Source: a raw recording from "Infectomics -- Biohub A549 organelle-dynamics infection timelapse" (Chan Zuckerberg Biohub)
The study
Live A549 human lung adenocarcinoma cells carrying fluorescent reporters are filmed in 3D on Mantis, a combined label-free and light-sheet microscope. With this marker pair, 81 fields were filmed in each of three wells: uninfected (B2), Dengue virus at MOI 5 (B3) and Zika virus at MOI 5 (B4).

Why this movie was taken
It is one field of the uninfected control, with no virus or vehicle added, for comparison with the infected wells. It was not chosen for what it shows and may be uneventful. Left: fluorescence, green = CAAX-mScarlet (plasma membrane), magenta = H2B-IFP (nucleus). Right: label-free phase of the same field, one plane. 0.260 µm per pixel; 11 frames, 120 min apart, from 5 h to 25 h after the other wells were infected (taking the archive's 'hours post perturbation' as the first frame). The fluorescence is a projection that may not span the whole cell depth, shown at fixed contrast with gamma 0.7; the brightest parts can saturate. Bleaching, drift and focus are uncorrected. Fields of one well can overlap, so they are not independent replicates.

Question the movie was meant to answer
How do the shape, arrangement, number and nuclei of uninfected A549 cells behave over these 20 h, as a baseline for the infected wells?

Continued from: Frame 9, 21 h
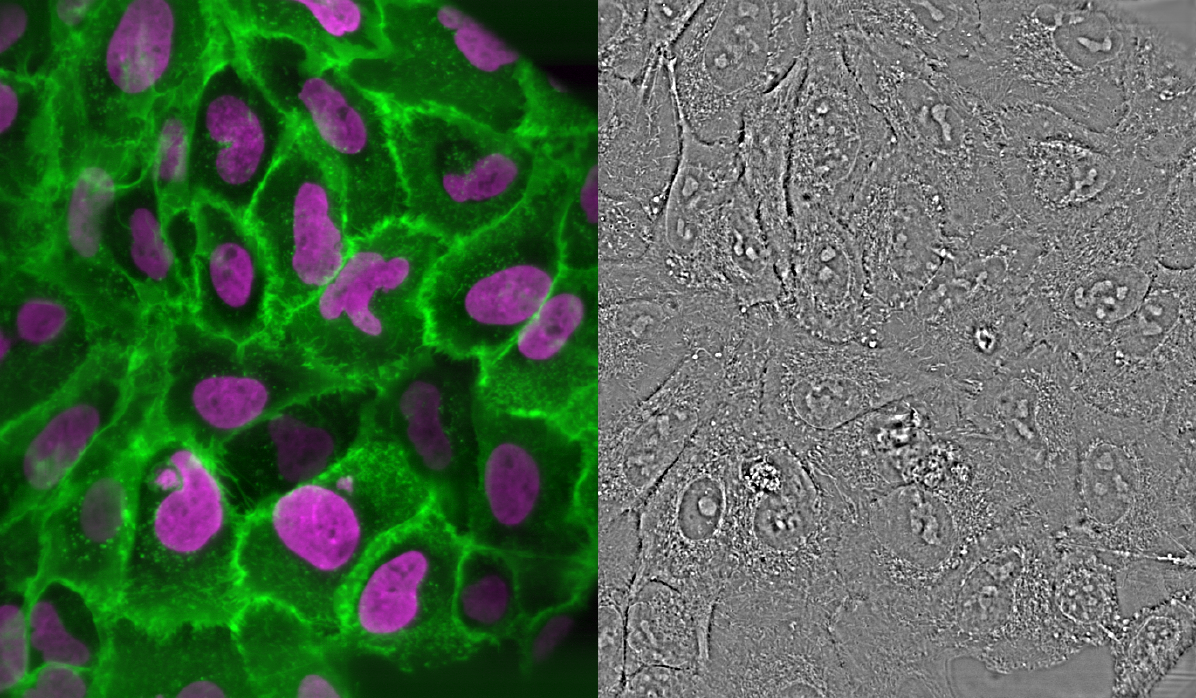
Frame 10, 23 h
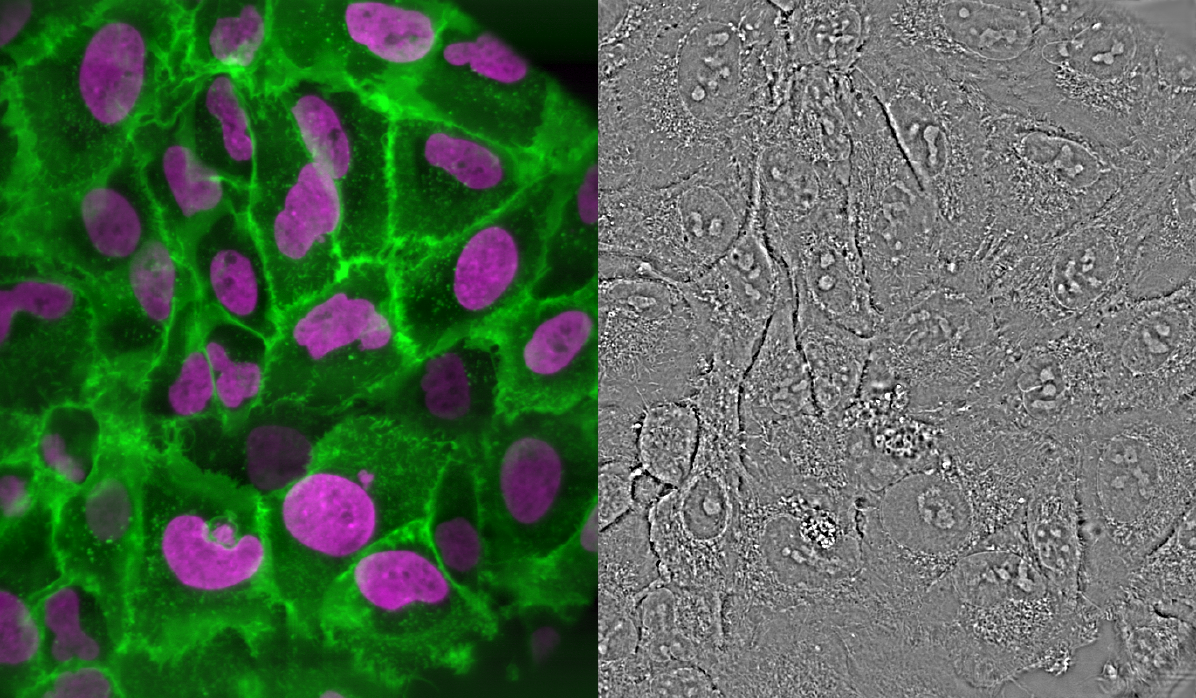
Proliferation and spreading continue, and one cell has probably completed division between frames. Where a single smooth nucleus stood above the dim cell at 21 h, two smaller nuclei now lie about 10 µm apart, with a straight CAAX-labelled boundary between them. Their chromatin is already decondensed and one is lobed. The mitosis itself was missed, so arrival of a neighbour remains possible.

The strongly lobed daughter of the notched-nucleus cell has drawn its nucleus into a compact, still wrinkled mass, so much of that lobing was temporary. Its probable sister is now about 31 µm away. The dim pair has also separated, to roughly 45 µm, and both nuclei are rounder.

The curved nucleus has moved about 14 µm and wraps the H2B body from below. CAAX-labelled membrane still rings that body, now very clearly, which favours debris in an internalised vacuole. Next door, most granular material now lies over the dim cell while the H2B body stays by its nucleus, again favouring a micronucleus. Spreading cells have nearly closed the lower open area.

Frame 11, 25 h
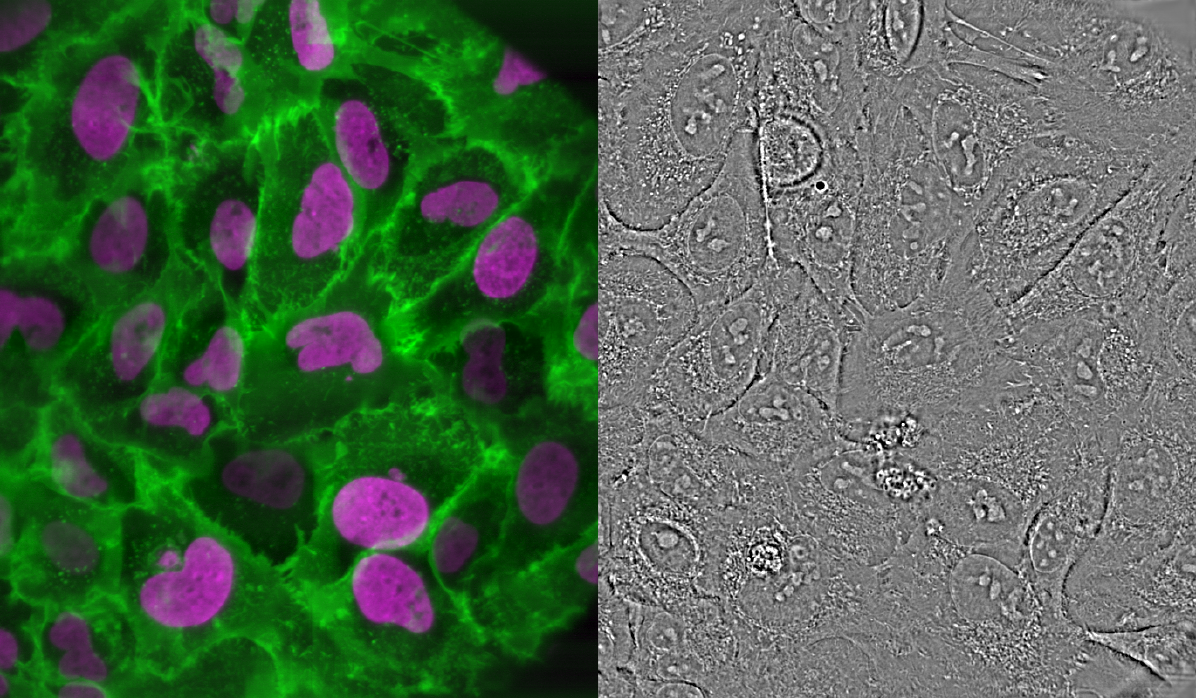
The sheet ends the film nearly confluent but still mobile. One cell has newly rounded up in the upper sheet: phase shows a smooth circular body with no nucleoli and only faint H2B specks, about 8 µm from where a now-missing interphase nucleus lay at 23 h. That cell has probably entered mitosis and lifted its chromosomes above the projected depth; its smooth, unblebbed outline fits this better than death. Early death remains possible, and no later frame can decide.

The close pair from 23 h is now about 15 µm apart, fitting daughters separating. The dim pair has reached about 64 µm, and one of its nuclei is pinched without condensing.

The lobed daughter nucleus stays compact, its long arms still withdrawn, but a narrow cleft divides one end; a tiny H2B body beside it may be a micronucleus.

The established micronucleus moved about 8 µm as its nucleus moved about 13 µm, leaving the granules over the dim cell, while the other H2B body stays with its membrane ring and granular cluster in the curved nucleus's shifting indentation. Migration, division, probable clearance of dead material and irregular nuclei therefore all belong in the uninfected baseline.

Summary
These A549 cells behave as a loose epithelial sheet. They spread over free substrate, exchange neighbours and divide, while CAAX-mScarlet outlines their edges and H2B-IFP their chromatin. At 5 h they had internal gaps, a large open area and two round, probably dead bodies resting on them. By 9 h granular clusters had replaced those bodies in the cells beneath. From 7 to 11 h cells slid into the gaps, often 8–25 µm between frames, while new gaps opened, crossed by probable retraction fibres. At 13 h one cell was in prometaphase, and by 15 h two interphase nuclei had replaced it. Division was most evident at 17–19 h: a rounded pair and a second prometaphase cell gave interphase nuclei, and the notched-nucleus cell reached late anaphase or telophase. Its probable daughters had spread by 21 h, one strongly lobed, and another pair probably formed by 23 h. At 25 h the sheet was nearly confluent, with one rounded cell probably in mitosis. The known mechanics, cortical rounding and adhesion-guided re-spreading, fit these events, but the film did not measure forces.

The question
The movie answers partly. Arrangement and shape are clear: cell-free substrate fell from about a fifth of the field (5 h) to under 1% (21–25 h), and most cells stayed flat except during probable divisions. Visible nuclei, including those cut by the border, rose from roughly 18 to a little over 30. Division contributed (probably 5–7, then 13–15, 15–19 and probably 21–23 h), but migration across the borders prevents a growth rate. Most nuclei were smooth, yet notches, bends, lobes and dim H2B occurred without virus (5, 9, 11, 21, 25 h). No cell was seen dying, but the two round bodies at 5–7 h suggest some death before filming or outside the field; the 2 h sampling could miss more. One field cannot give the variation needed to compare infected wells.

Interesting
1. Uninfected cells probably cleared dead material. Two round bodies at 5–7 h became granular clusters by 9 h; one cluster held H2B specks at 11 h and a membrane-ringed H2B body from 13 h, which indented the nucleus (moderate confidence in uptake). Airway epithelial cells can ingest apoptotic cells [PMC7448217]. A different H2B body stayed by its nucleus from 5 to 25 h without a visible ring and is probably a micronucleus. LAMP1 and lamin staining with full-depth imaging would test both. Such granules and H2B bodies could be mistaken for infection damage.

2. The notched nucleus kept its shape for hours, yet its cell divided, and one probable daughter was strongly lobed at 21 h, then compact with smaller clefts at 23–25 h. Its envelope may have re-formed unevenly after faulty segregation, or neighbours may have deformed it. The lobing and its partial recovery are clear; lineage is probable and cause unknown. Imaging lamin and chromosomes every few minutes would test this.

3. A dim-H2B cell apparently gave two dim nuclei at 19 h, which separated to about 64 µm. Low reporter expression may be inherited, through silencing or few integrated copies (moderate confidence; immigration possible). Lineage tracking, sorting dim cells and measuring reporter copies would test it. Dim nuclei could also bias automated counts.

